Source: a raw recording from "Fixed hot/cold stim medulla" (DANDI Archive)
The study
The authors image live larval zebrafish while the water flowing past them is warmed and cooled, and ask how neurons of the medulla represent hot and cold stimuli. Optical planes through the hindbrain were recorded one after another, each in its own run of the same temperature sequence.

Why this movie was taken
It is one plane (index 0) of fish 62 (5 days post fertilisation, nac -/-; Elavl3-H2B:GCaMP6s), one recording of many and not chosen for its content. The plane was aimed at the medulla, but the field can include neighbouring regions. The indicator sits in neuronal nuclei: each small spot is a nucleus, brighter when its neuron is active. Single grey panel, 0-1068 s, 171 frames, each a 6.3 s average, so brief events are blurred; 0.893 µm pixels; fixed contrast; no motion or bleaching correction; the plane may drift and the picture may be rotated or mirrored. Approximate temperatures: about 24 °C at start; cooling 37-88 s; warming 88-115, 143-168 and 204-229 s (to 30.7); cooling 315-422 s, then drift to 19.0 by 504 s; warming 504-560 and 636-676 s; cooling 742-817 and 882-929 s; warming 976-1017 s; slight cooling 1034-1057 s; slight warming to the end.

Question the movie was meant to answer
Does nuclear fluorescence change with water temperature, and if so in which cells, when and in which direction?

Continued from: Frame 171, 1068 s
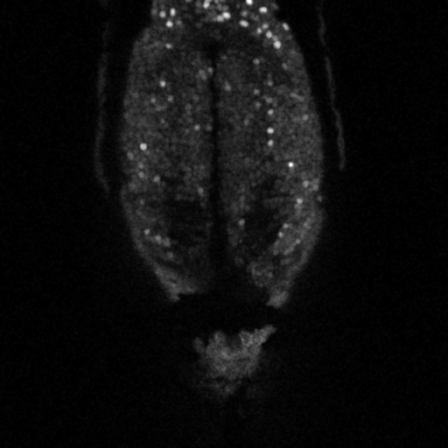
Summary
From other work, skin thermosensory neurons feed the hindbrain, whose networks adjust swimming. Here, calcium in neuronal nuclei followed two kinds of variable. One set of neurons tracked temperature level. A midline row of about ten cells facing the hazy mass, with partners across the midline, was bright at 75-101, 402-503 and 905-980 s, the cold end of all three deep coolings, and fell within seconds to about 25 s of each rewarming. Neurons near the narrow end did roughly the opposite, brightening at 170-240 and 653-691 s and fading in cooling.

A second set fired in brief two-sided episodes: the upper lateral column, a transverse midline trio and matching cells opposite, in varying combinations near 38, 107, 371-402, 836, 898, 917-924 and 961 s. Their rises clustered on frames where the tissue moved, so a motor or arousal state probably drives them, although swimming was not recorded and plane shifts exaggerate some changes. Broad lateral ensembles at 521-528 and 1005 s also began in movement-smeared frames.

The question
Yes, in many cells. Of 172 bright nuclei measured after alignment, 52 were clearly brighter in cold and 18 in warmth (correlation with temperature beyond ±0.5). That is 41%, against about 4% when the temperature record is shifted in time. Two other planes of this fish and one plane of another fish gave 32-40%, again mostly cold. The row was about five times brighter below 21 °C than above 25 °C. It stayed largely silent while water cooled from 30 to 24 °C, so it follows cold level rather than cooling rate. It also fired at 0 and 38-57 s in milder water, so cold is not its only drive.

The warm group, at the narrow end, is less certain. Several members were also bright in the first minute or stayed bright in early cooling, and the fine tissue pattern there changes with temperature, so a thermally linked plane shift may contribute. No sustained code for warming or cooling rate was evident. Plane-corrected traces and recorded behaviour are needed.

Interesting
1. The midline row switched on near 22-23 °C each time but switched off at about 20-22 °C, soon after warming began. It could combine cold level with direction of change, and it sagged during the long hold, suggesting adaptation. I am fairly confident it recurs, less so of the mechanism. Slower calcium clearance in cold could add brightness, but the row's selectivity argues against this as the main cause. Stepped holds in random order, with trigeminal silencing, would test this.

2. Three aligned lower-column cells were active at 0, 163, 911 and 1068 s at different temperatures, yet on average were brighter in cold. They may mix premotor and thermal signals. Confidence is moderate. Tail recording, reticulospinal backfills and atlas registration would separate these.

3. Cells flanking the narrow group were bright at 24-27 °C after long warmth but dim at the same temperature after cold. This could be thermal history in the circuit or a plane that shifts with lag. Confidence is low. Volumetric imaging with a structural marker would decide.

